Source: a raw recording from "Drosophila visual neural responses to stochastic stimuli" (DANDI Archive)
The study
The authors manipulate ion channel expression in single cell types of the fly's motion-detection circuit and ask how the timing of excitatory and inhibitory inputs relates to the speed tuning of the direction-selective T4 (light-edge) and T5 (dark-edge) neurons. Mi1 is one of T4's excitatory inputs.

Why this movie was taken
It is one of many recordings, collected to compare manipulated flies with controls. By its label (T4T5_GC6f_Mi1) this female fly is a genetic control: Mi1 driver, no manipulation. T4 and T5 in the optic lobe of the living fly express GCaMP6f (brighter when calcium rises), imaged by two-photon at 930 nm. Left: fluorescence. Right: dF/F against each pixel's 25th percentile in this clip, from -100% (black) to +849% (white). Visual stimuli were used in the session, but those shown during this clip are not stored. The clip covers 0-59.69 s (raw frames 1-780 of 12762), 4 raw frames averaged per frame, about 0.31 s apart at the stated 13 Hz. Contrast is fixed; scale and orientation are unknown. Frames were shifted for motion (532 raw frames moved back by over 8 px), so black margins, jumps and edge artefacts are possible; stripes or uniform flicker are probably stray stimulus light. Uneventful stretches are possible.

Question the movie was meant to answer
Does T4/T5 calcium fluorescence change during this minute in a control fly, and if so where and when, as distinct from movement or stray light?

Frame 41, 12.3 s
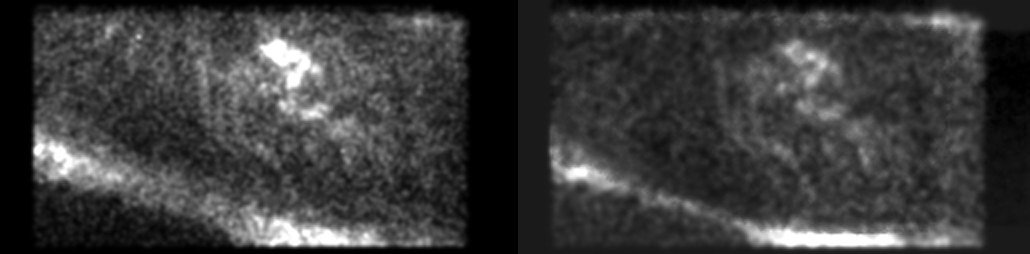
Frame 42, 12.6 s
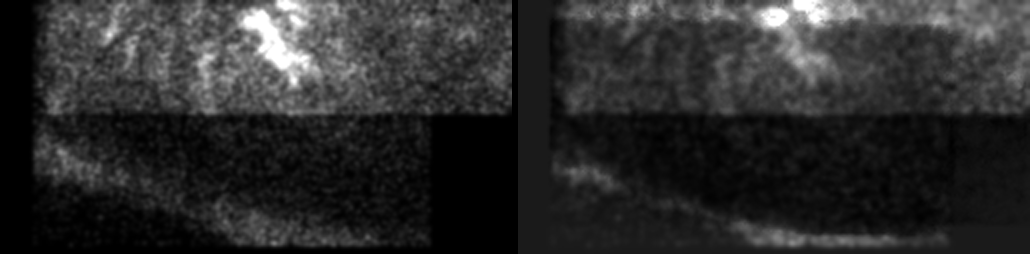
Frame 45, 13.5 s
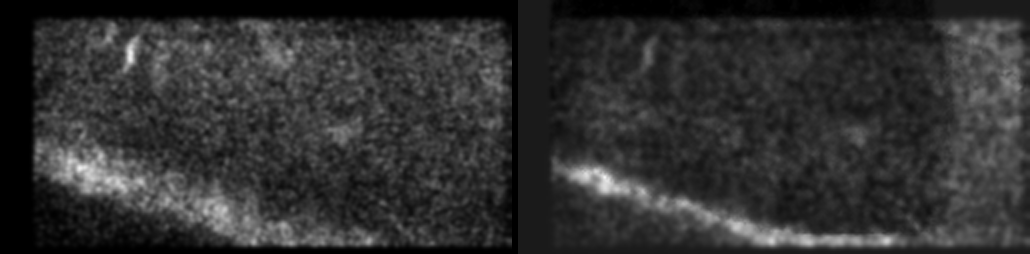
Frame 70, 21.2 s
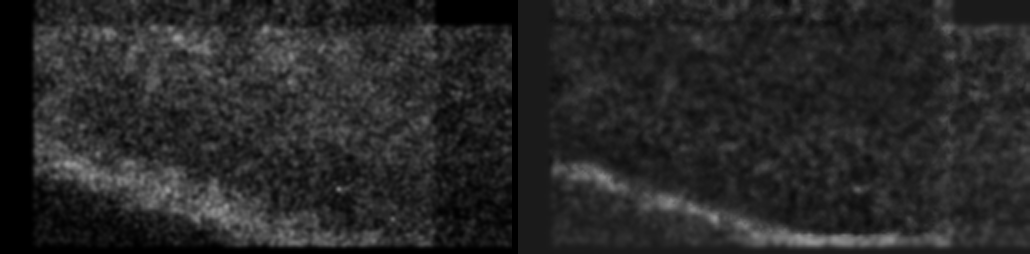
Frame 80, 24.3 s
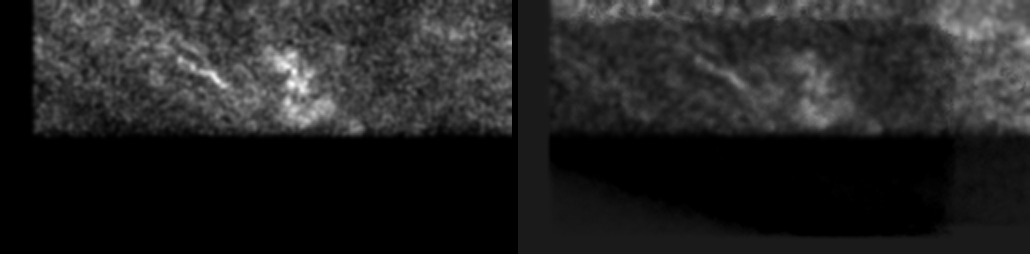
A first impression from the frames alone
Waves alternate between recruiting the band and leaving it silent, which may separate T4 from T5 without a genetic label. Seen: the band brightens with waves 1 and 3 and at its lower end with wave 5, and those clusters look the most intense. It does not brighten with wave 4, nor with wave 2 while in view, and those clusters look dimmer. Known: T4 and T5 share lobula plate layers but have dendrites in the medulla and lobula respectively. Inference: if the band is medulla layer 10, odd waves are light-edge T4 responses and even waves dark-edge T5 responses. Combined with the two tracks, the clip would show polarity and direction separately. The band soon leaves view in wave 2.

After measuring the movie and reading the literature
Marginal band brightens more to light edges
In four flies, a bright strip at the margin of the optic lobe brightened more when a light edge crossed the screen than when a dark edge did, although activity deeper in was often strong for both, which fits the strip holding dendrites of the light-edge cells (T4), an identity this recording cannot prove.

What cannot be settled comes first. No stimulus log, anatomical marker or single-cell-type line was available, so the band's layer and cell type are inferred. In the main movie wave 2 loses the band from view, and wave 5 is cut by the clip end.

A marginal band and a travelling interior cluster brighten in five waves. The first reader proposed that odd waves, which recruit the band, are T4 responses to light edges, and even waves T5 responses to dark edges. Leaked screen light gives a substitute for the log: in all six movies it rises at waves 1, 3 and 5 and falls at 2 and 4, in 30 of 30 cases. The polarity part of the proposal is therefore very likely right.

The band was then measured in the four movies where it is visible. Comparing edges moving the same way, the light edge gave the larger band response in 8 of 8 pairs. Only five pairs are informative, since one includes the partly lost wave 2 and rec_15983382 shows no interior response to dark edges. The best case is rec_15983117: 3.93 and 2.98 dF/F at light edges, 0.22 and 0.32 at dark edges, with an active interior each time. The main movie gives 2.19 against 0.34 for waves 3 and 4. Cluster tracks exclude direction as the cause in the main movie and rec_15982787.

Several measurements go the other way. In rec_15982787 the dark wave 2 (0.38) slightly exceeds controls (0.31) and equals the light wave 3 (0.36). Wave 3 of rec_15983382 (0.95) lies below its highest control (1.82), because its band brightens in patches without a wave. So does the band in the main movie at frames 120-128. No movie shows a tracked band rise in wave 5, apart from the lower end in the main movie's last frame. Odd clusters are stronger in the main movie and rec_15983117 but weaker in rec_15982787. A difference in fibre paths seen by eye did not survive measurement.

Four-frame averaging and refilled margins can dim the band, and the display saturates in wave 1. They could explain the missing wave 2 band, but not the sweep in rec_15983382, which has no large shifts.

The best reading is that the band is mainly T4 dendrites in medulla layer 10, at about 80%. That is expected: the anatomy and polarity are known (PMC5582866), and sorting T4 from T5 terminals by edge response is an established method (PMC13211874). The source paper could not be read. What remains is practical: stray light recovers edge polarity in these six deposited recordings.

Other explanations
1. Band is not layer 10, or dark edges recruit a part out of view (about 13%). For: no marker, cropped band, rec_15982787 wave 2. Against: rec_15983117 wave 2 has the band in view in 8 of 8 frames and an active interior, local band 0.22 against 3.93 at wave 1.
2. Motion, registration or frame averaging (about 4%). For: shifts accompany waves, 4-frame averages mix covered and blank rows, wave 2 loses the band. Against: rec_15983382 has no large shifts and its band sweep is visible; partly covered frames were dropped.
3. Stray light itself (under 2%). Against: main corner level rises from about 20 to 54 raw units, spread out; the band rises locally by hundreds of raw units and travels; stray light was subtracted.
4. Direction or general response strength (about 5%). Against: centroids above; in rec_15982787 dark-edge clusters are stronger than light-edge ones although the band is weaker.

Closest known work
Nearest, PMC13211874 (opened at passages): GCaMP6f in T4 and T5 together; ON and OFF edges in four directions used to identify T4 and T5 axon terminals automatically. Same: separation by edge response without a separate label. Differs: terminals only, not the dendrite band.
PMC5582866 (opened at passages): T4 dendrites in the innermost medulla layer, T5 dendrites in the lobula; T4 responds to brightness increments, T5 to decrements (citing Maisak et al. 2013, not opened); ON/OFF edges used to separate them. Same logic; the passages read show no plane with band and terminals together.
PMC8371135 (opened at passages): T4/T5 dendrites respond to ON/OFF; T5 dendrites recorded in the lobula. Different question.
PMC5047565 (abstract only): lobula plate terminals as a retinotopic motion map; relevant to the travelling cluster.
Left as new: at most the joint view of band and cluster in one plane, and stray light as a stand-in stimulus record; neither was searched exhaustively.

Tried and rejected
Fibre paths as a polarity marker: by eye they seemed to differ, but boxes did not separate them. Upper-left box, waves 1-5: main 82, 110, 54, 59, 33 (controls 29-51); rec_15982787 110, 102, 79, 60, 57 (45-49). Band-side box: main 147, 61, 39, 24, 60 (20-26); rec_15982787 88, 75, 50, 50, 57 (32-49). Boxes may include the cluster; claim withdrawn.
Interior percentile: failed its positive control in rec_15983382, replaced by pixelwise change.
Fixed band baseline: drifts in rec_15982787, so a local baseline was added; both are reported.
Registration failed in 8 wave frames of the main movie, which took a neighbour's shift.
Band/flank ratio and mean frame brightness rejected: the flank glows during waves, and the mean follows stray light. The bright line under wave 4 in the maximum map is probably the moving frame edge.

